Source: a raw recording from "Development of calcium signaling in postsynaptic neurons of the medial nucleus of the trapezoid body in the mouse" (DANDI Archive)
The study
The MNTB is an auditory brainstem relay of glycinergic neurons, each driven by a calyx of Held. The authors image calcium in slices from mice aged one day to three weeks, spanning hearing onset (about day 12), during receptor agonists or trains of electrical stimuli.

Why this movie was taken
It is one of many recordings across ages and receptors. DHPG, an agonist of group I metabotropic glutamate receptors, is applied in a run that also tests the blockers MPEP (against mGluR5) and 'JNJ' (probably an mGluR1 blocker; the file does not say). The mouse is labelled postnatal day 7, but its dates give day 5. Times, order and doses of drugs are not stored. Left: widefield GCaMP fluorescence (brighter when calcium rises), fixed contrast, not bleach-corrected. Right: dF/F against the first 40 s, roughly bleach-corrected, black -6.1%, dark grey no change, white +18.4%. 96 frames over 1427 s, about 15 s apart (one in 5 raw frames), so brief events may be missed; pixels binned 4x4, scale not recorded. Motion is uncorrected: paired light and dark edges suggest tissue movement, slowly darkening cells may be bleaching, and bands or uniform shifts may be optical.

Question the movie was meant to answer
Does calcium in MNTB cells change during a run with DHPG and these blockers, and if so when and in which cells?

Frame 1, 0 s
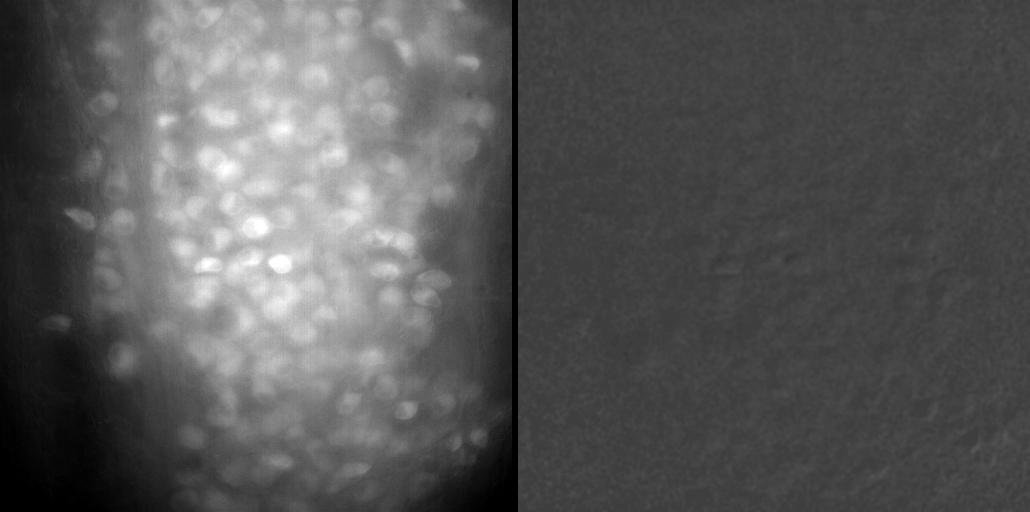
The MNTB principal neurons are packed here as dozens of rounded, GCaMP-filled cell bodies in a dense band, with a few outlying cells along one flank. In the mature circuit each would be driven by one calyx of Held, relaying sound timing as glycinergic inhibition. At about day 5 to 7, before hearing onset, calyces are still maturing, and in vivo activity is known to come from spontaneous cochlear bursts; a slice is cut off from that cochlear drive.

DHPG should activate group I mGluRs, which couple through Gq and phospholipase C to IP3 and release calcium from the endoplasmic reticulum, often followed by store-operated or depolarization-driven entry. MPEP would remove the mGluR5 share and JNJ, probably, the mGluR1 share, so the run asks which receptor carries the response at this age.

For now the population appears at rest: dF/F is almost uniformly near zero, with only faint paired edges around some cells that fit slight tissue movement. This frame belongs to its own baseline, so that flatness is partly built in. Cells differ in raw brightness, but this probably reflects GCaMP expression, depth and overlying blur as much as resting calcium; a few very bright, filled somata could be calcium-loaded or stressed.

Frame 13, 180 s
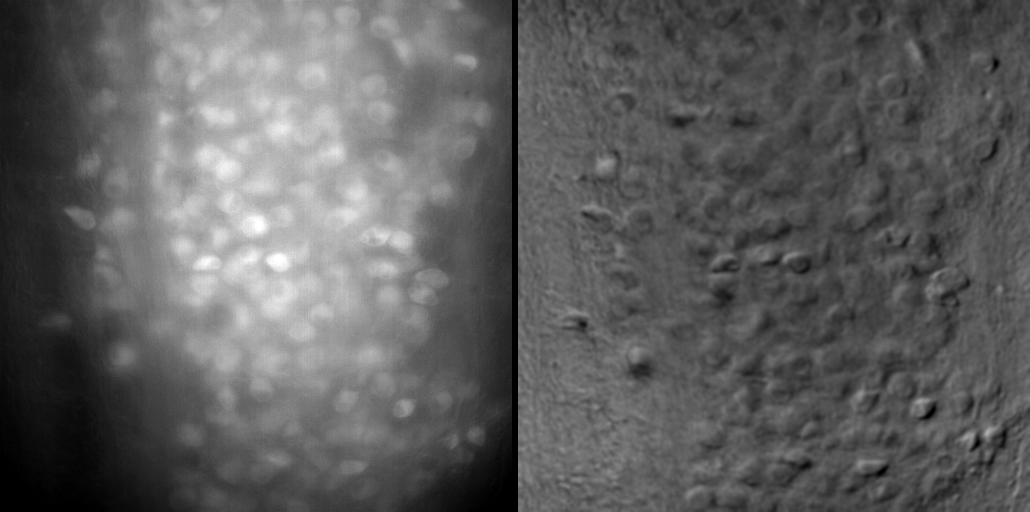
The MNTB neurons show no convincing population calcium response over these three minutes. A strong group I mGluR response would be expected to fill many somata with signal. Instead, most cells carry a light edge on one side and a dark edge on the other, growing steadily from about 60 s and pointing the same way across the nucleus. That fits the slice drifting slightly, and the ring-like outlines suggest some focus change too.

The dim tissue flanking the nucleus begins to rise in dF/F at about 150 s, by 3 to 4%, while the cell-packed band gains only about 1%. The rise starts abruptly, which uneven bleaching would not do, and calcium entry would not be expected to favour cell-poor tissue. A little light added over the whole field is likelier, because it is a larger fraction of a dim baseline. A solution change could do this, but that is a guess. Transient dark bands at 30 to 60 s and 105 to 120 s cross all structures and are optical.

One outlying neuron on the sparse flank looks more filled than edged from about 90 s. Its blurred soma is also beginning to sharpen, so movement into focus may explain much of this, though a small calcium rise is not excluded. Whether DHPG has reached the slice yet, or a blocker is already present, is unknown.

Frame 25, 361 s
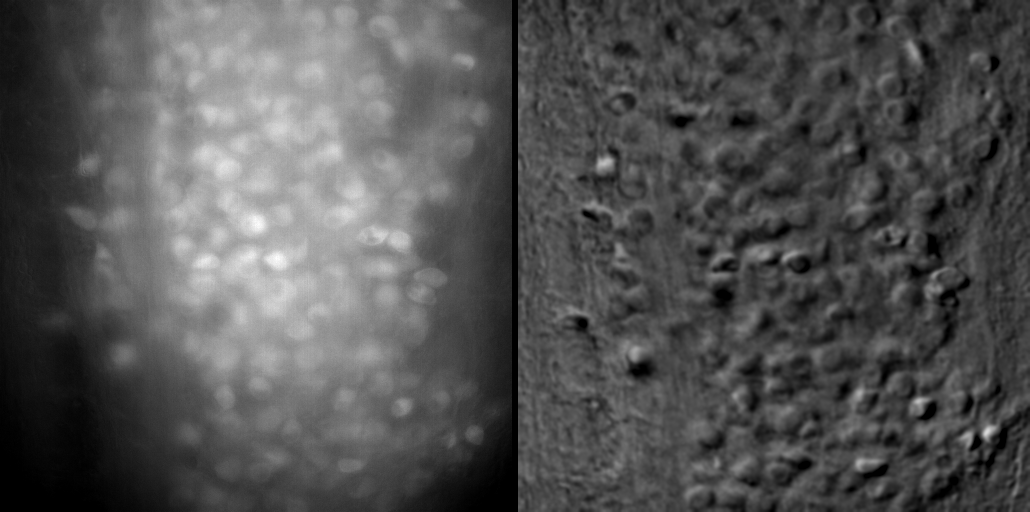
The MNTB neurons still show no shared calcium rise. Their light and dark edges deepen, but whole somata do not fill together, as strong IP3-driven release across the population would be expected to make them do. At 300 s the edges abruptly strengthen and tilt sideways throughout the nucleus, and by 315 s they have returned. A brief jolt to the slice explains this better than a calcium burst, because every cell shifts together and gains a dark side along with its bright one. A solution change could have caused the jolt, but that is a guess.

The outlying neuron noted earlier keeps brightening and still looks filled, but its soma is shrinking from a broad blur to a smaller, crisper outline. The cell moving into focus therefore explains much of its rise, although a slow, private calcium rise in a stressed cell remains possible. A few neighbours darken instead, through movement, bleaching or both.

The cell-poor flank holds its raised dF/F until about 315 s and by 361 s has fallen back toward the level of the nucleus, so the whole rise lasted a little over three minutes. Such an episode, with a clear start and end, fits light added and then withdrawn better than bleaching or calcium in neurons. Either DHPG is absent, blocked or not yet acting, or its effect is too small or brief to see here.

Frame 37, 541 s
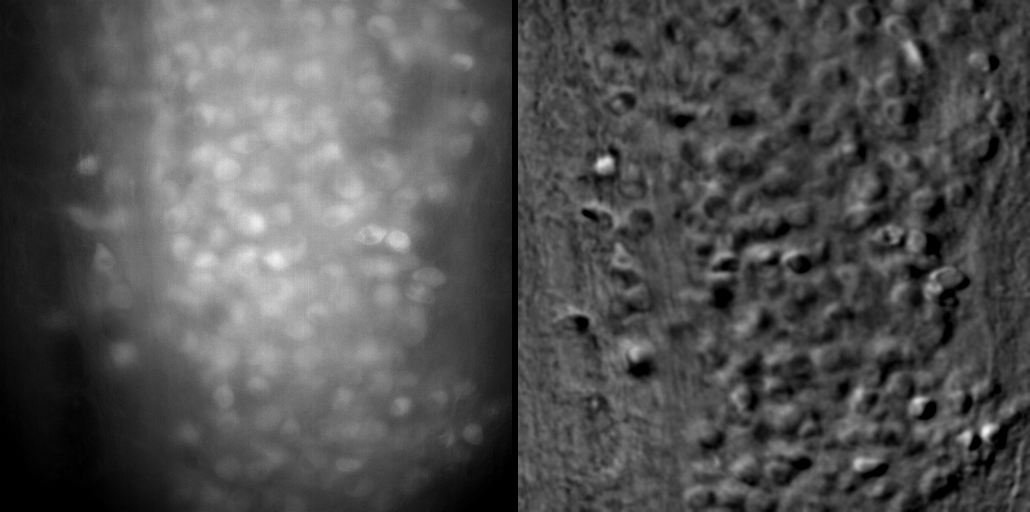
The MNTB neurons remain without a detectable shared calcium response at this sampling. Over these three minutes the same cells keep the same paired edges, only slightly deeper, and no group of somata fills together. From about 436 to 481 s the two ends of the nucleus darken, but cells and the fibre-rich tissue between them dim alike and recover by 496 s, so this is a field-wide optical shift rather than calcium being cleared from neurons.

The outlying neuron stays bright and filled, without the decay expected of a brief release from stores. Its soma continues to look more compact and crisper in the raw fluorescence, and a triangular neighbour is doing the same, so movement into focus remains the stronger explanation. A sustained calcium load in that one cell is still possible.

The silence cannot distinguish effective mGluR block from DHPG not yet being present, or from a weak receptor response at this age.

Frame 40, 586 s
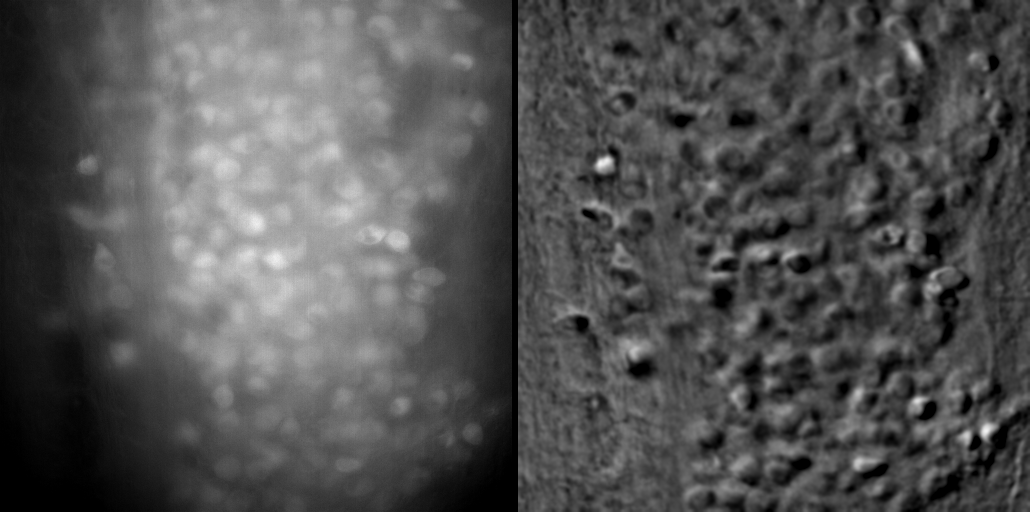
The MNTB neurons did not visibly change over these 45 s. The same somata keep the same paired edges at the same strength, no cell newly fills, and the slight shading differences between samples touch cells and surrounding tissue alike. The slice has therefore nearly stopped drifting, which makes this a cleaner stretch in which to spot a response than the earlier minutes, and still none appears.

The outlying neuron holds its bright, filled signal without rising or decaying. A brief release from stores would normally be pumped back or extruded within this time, so the plateau fits a cell now sitting stably in better focus, or less likely one carrying a sustained calcium load.

A slow or lasting group I mGluR response in many cells is thus not evident here, but short transients falling between samples would be missed.

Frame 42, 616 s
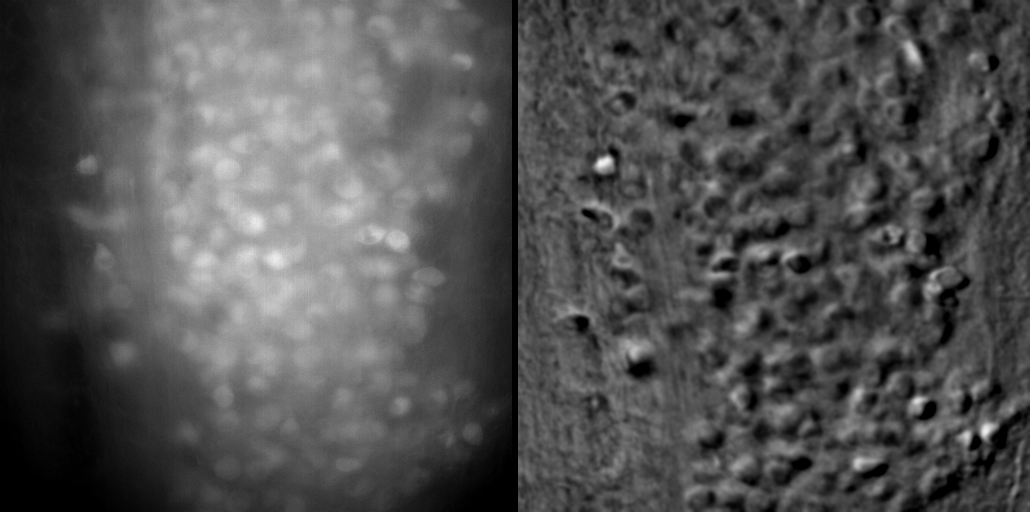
The MNTB neurons did not visibly change their calcium over these 30 s: the same somata keep the same paired edges, and none newly fills. At 601 s both ends of the nucleus dim, but the surrounding tissue dims with the cells and all recover by 616 s. This repeats the optical shift seen around 450 to 480 s, and a calcium fall would not be expected to include the cell-poor tissue.

The outlying neuron returns to the same filled level, as do the few bright cells on the opposite margin. Their persistence fits a stable change in focus or position better than repeated store release, which would probably rise and fall between samples, although a steady calcium load remains possible.

Ten minutes in, the run still gives no evidence of a sustained group I mGluR response, and without drug times it cannot say whether the receptors are blocked, unresponsive or not yet stimulated.

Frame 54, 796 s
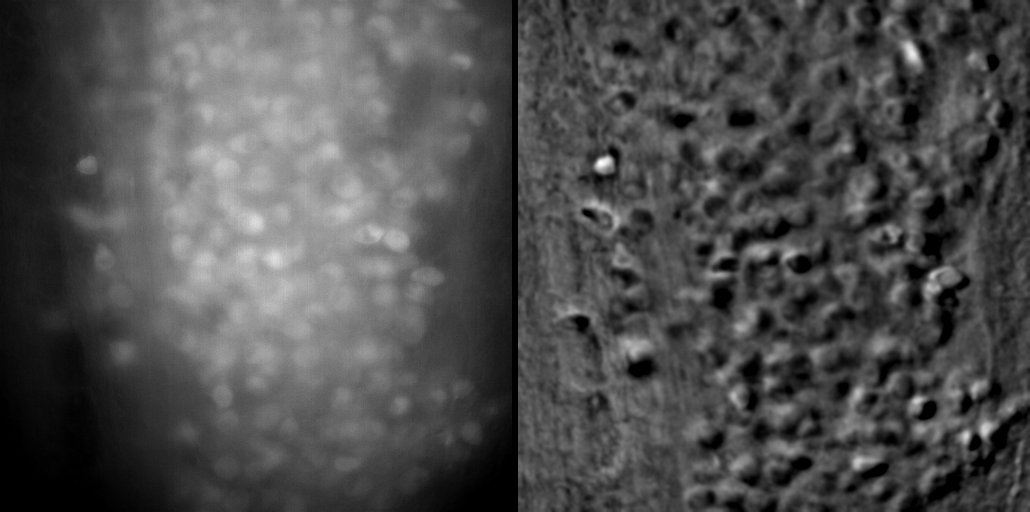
The MNTB neurons still show no shared calcium rise across these three minutes: no group of somata newly fills, and their paired edges barely change. Both ends of the nucleus dim in two separate single samples, at 706 s and more strongly at 736 s, but neurons and surrounding tissue darken together and recover by the next sample each time. This is the earlier optical shift again rather than calcium extrusion.

On the margin opposite the outlying neuron, a few brighter cells lose a little signal, including one of the conspicuous bright pair. That soma is also becoming wider and softer as it dims, so it is probably leaving focus rather than losing calcium, although bleaching may add to the decline.

The outlying neuron stays filled. Its dF/F is near the top of the display, but its raw fluorescence is not clipped and holds a steady plateau, which fits a cell sitting in stable focus. A sustained population response to DHPG remains absent, whatever drug is in the bath.

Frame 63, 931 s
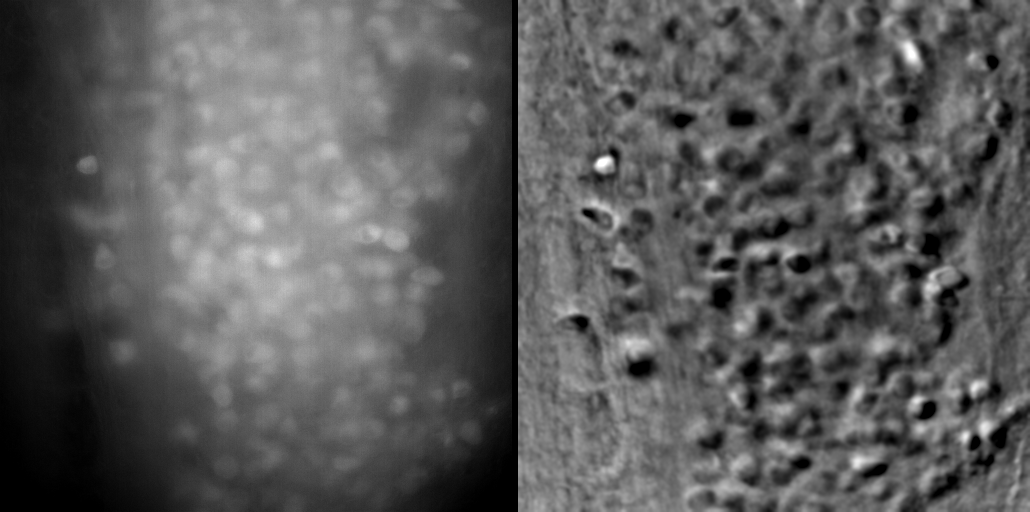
The MNTB neurons again show no calcium rise of their own. Their somata keep the same paired edges throughout, the outlying neuron stays at its earlier level, and the bright margin cells fade only slightly.

What changes is the light over the whole field. Between 916 and 931 s the flank beside the nucleus rises smoothly in dF/F, most where raw fluorescence is dimmest, the opposite margin rises less, and the packed nucleus rises by only about 1%. In absolute terms, though, cells and cell-poor tissue gain roughly similar amounts of light, with no extra in the somata. A group I mGluR response in neurons would be expected to add most where GCaMP-filled cells are packed. A small amount of light added everywhere fits better, since it is a larger fraction of a dim baseline; the same would explain the flank's earlier rise and fall. Its source could be stray light or a weakly fluorescent drug entering the bath, but that is a guess. Calcium in glia or fine processes is not excluded, though so smooth and even a rise, with no cell shapes, argues against it.

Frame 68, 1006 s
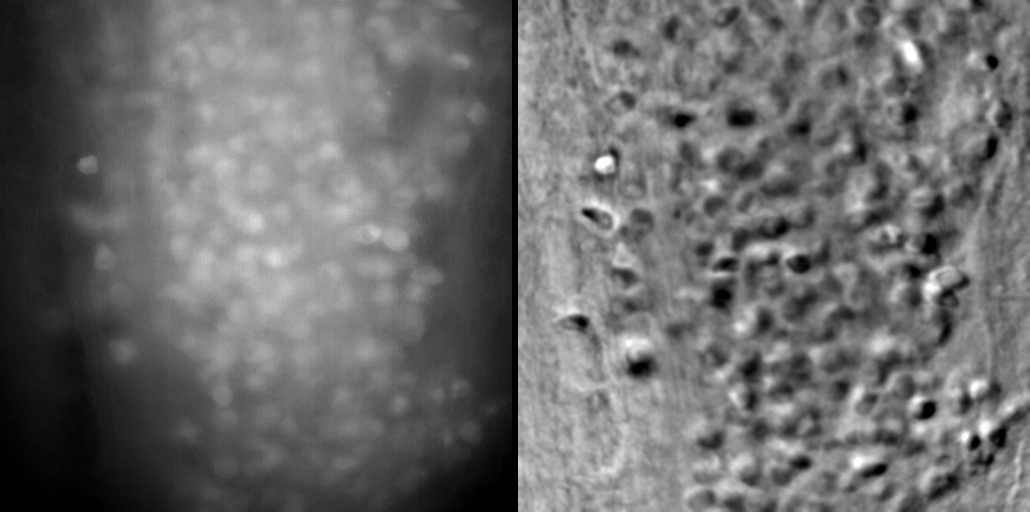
The MNTB neurons still show no calcium rise of their own over these 75 s. Individual somata keep the same pattern of light and dark edges, none newly fills, and they do not brighten relative to the tissue around them, so neither a slow rise nor a lasting plateau from store release is evident. At 961 s cells and surrounding tissue dim together at both ends of the nucleus, then recover by 976 s, repeating the optical shift.

The cell-poor flank climbs smoothly to nearly 9% dF/F by 1006 s, while the packed neurons reach only about 4%. Both have nevertheless gained about the same absolute amount of light, because the neurons' baseline is roughly twice as bright. Calcium in GCaMP-filled neurons would instead add most light where the cells are, so this strongly favours slowly added background light. A weakly fluorescent drug washing in could produce it, but so could drifting illumination, so on its own it cannot time DHPG or a blocker. A diffuse calcium rise in glia or neuropil is less likely, as no cells or processes stand out as its source.

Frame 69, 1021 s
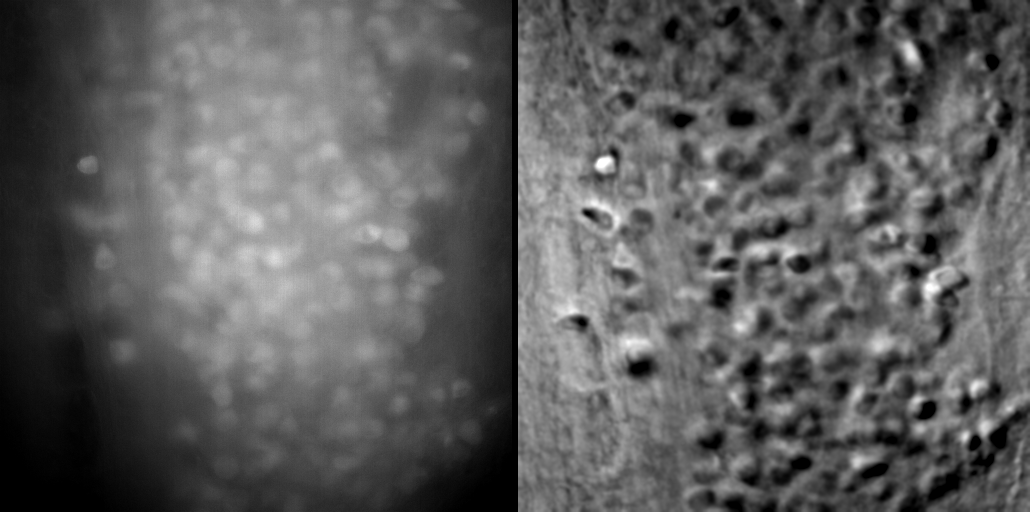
The MNTB neurons did not visibly change their calcium over these 15 s. The same somata keep the same paired edges, none newly fills, and the outlying neuron and bright margin cells hold their signal. The outlying neuron's dF/F is close to the display limit, but its unclipped raw fluorescence is steady too.

Both ends of the nucleus dim, but the cell-poor flank level with the lower end darkens along with the neurons, while mid-nucleus cells and the tissue beside them barely move. Somata that look blacker at the ends have therefore probably not lost calcium; the optical shift seen at 961 s and before has simply been laid over edges that were already dark.

The middle of the flank keeps its earlier lift and even gains slightly, so that slow rise has not reversed and is separate from this dimming. A sustained group I mGluR response is still not evident, and the missing drug times still leave the reason open.

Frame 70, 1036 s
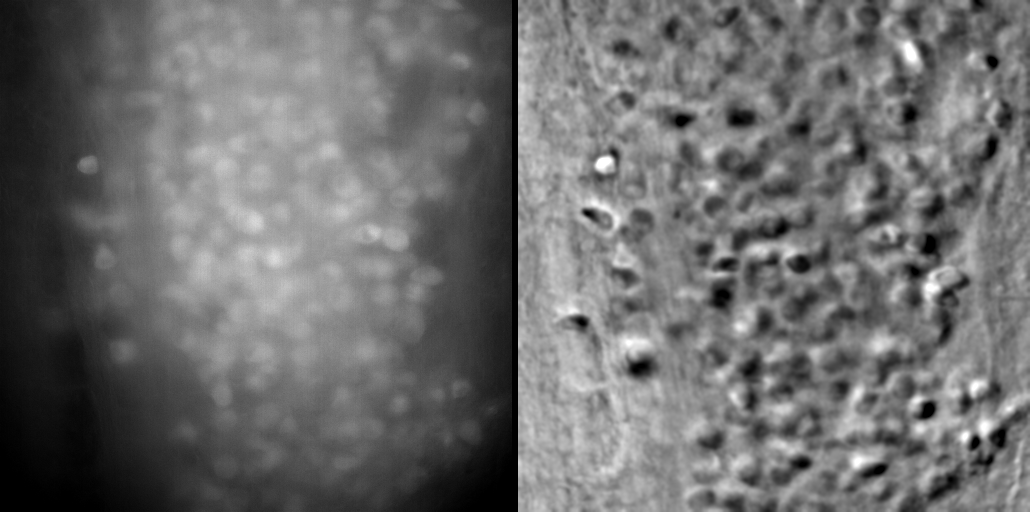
The MNTB neurons show no calcium response over these 15 s. Somata toward both ends of the nucleus look less black than at 1021 s, but the cell-poor tissue beside the lower end lightens with them, while mid-nucleus cells keep the same paired edges at nearly the same strength. This is recovery from the optical dimming, not neurons regaining calcium, and it supports the earlier reading that those cells had not lost any. A receptor-driven rise would be expected to fill somata more than the tissue between them, and none newly fills.

The outlying neuron and the bright margin cells hold their signal, and the outlying neuron's raw fluorescence, which is not clipped, shows no hidden change. With the dimming gone, the flank remains smooth and shapeless, so it still offers no sign of a glial or neuropil source. A sustained group I mGluR response remains undetected; brief ones could still be missed.

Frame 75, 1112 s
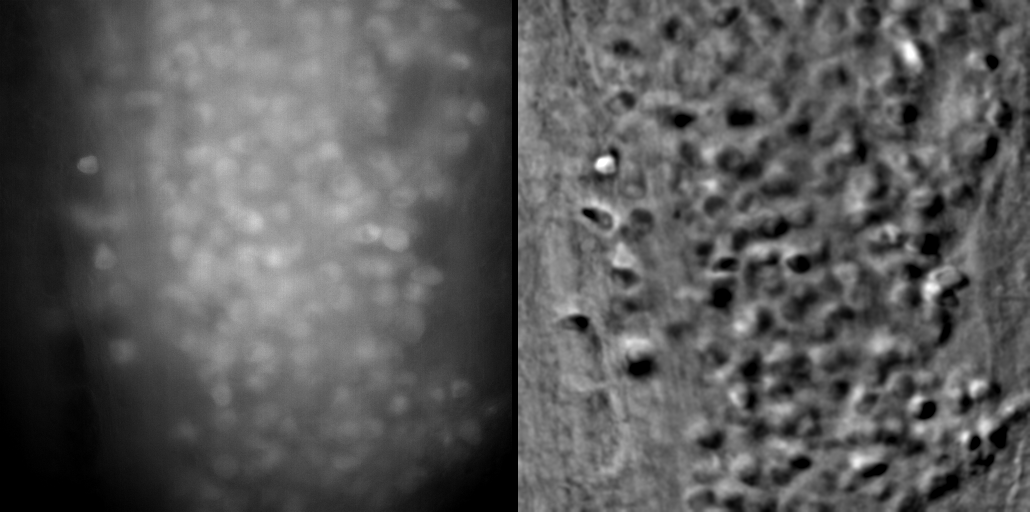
The MNTB neurons still show no calcium rise of their own over these 76 s. Their somata keep the same paired edges and none newly fills, so a lasting response to group I mGluR activation is again not evident. The outlying neuron and its triangular neighbour stay bright, and the former's raw fluorescence is steady to within a few percent.

The cell-poor flank now loses much of its earlier lift, slowly at first and then more clearly between 1097 and 1112 s. The opposite margin darkens too, while mid-nucleus somata fall less in dF/F, though they lose a broadly similar absolute amount of light. Calcium clearance from glia or neuropil could lower the flank, but the loss remains smooth, without cell shapes, and spreads over cells and cell-poor tissue alike. That fits added background light being withdrawn. A weakly fluorescent drug washing out, or fading stray light, could do this, but neither is shown. The last drop is one sample, so it may be partly a passing optical shift.

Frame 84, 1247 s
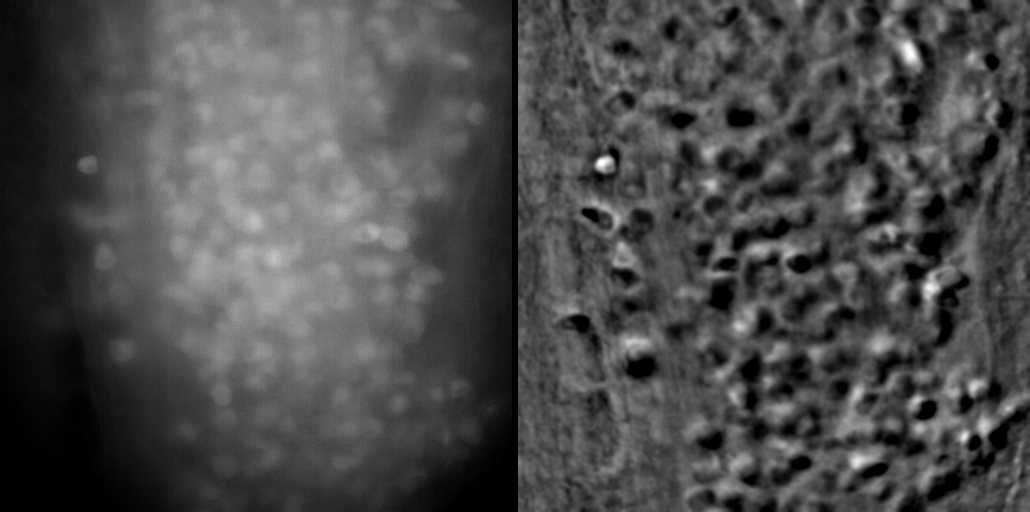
The MNTB neurons still show no shared calcium rise over these 135 s. The same somata keep their paired edges and none newly fills, so group I mGluR activation has again left no lasting response visible here. The outlying neuron also holds its signal in the unclipped raw fluorescence, and its triangular neighbour stays bright.

The cell-poor flank continues to lose its lift, mostly by about 1172 s and then more slowly. Because it does not rebound, the drop at 1112 s was the start of a sustained decline rather than mainly a passing optical shift. Glia or neuropil clearing calcium could fade this gradually, but the loss remains smooth across the flank and carries dark somata and pale fibre-like outlines down together. Withdrawal of added background light still fits better. A fluorescent drug washing out remains only a guess, so this decline alone cannot date an agonist or blocker.

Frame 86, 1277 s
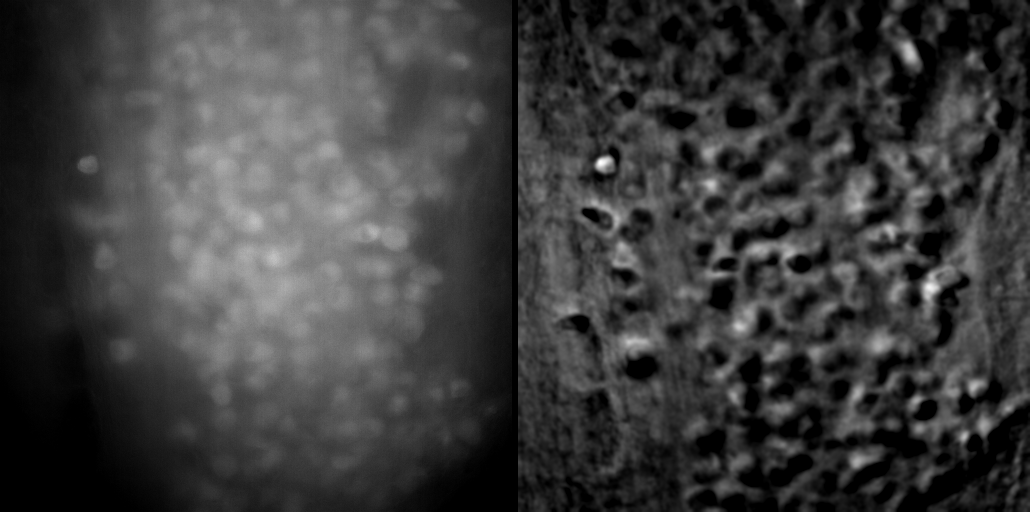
The MNTB neurons show no calcium response over these 30 s. Their somata look unchanged at 1262 s. By 1277 s those toward both ends of the nucleus look blacker, but fibre-rich tissue beside the ends dims with them, while mid-nucleus cells keep nearly the same paired edges. This is the optical shift seen repeatedly before. Real calcium loss, whether by extrusion or uptake into stores, should follow individual cells rather than spare the middle of the nucleus and include the tissue between cells.

The outlying neuron, its triangular neighbour and the bright margin cells keep their signal, so none shows a visible decay. No soma newly fills, so a sustained group I mGluR response remains undetected. At the dimmed ends, a small rise could be masked in this sample, which makes the mid-nucleus neurons the more reliable evidence of silence here.

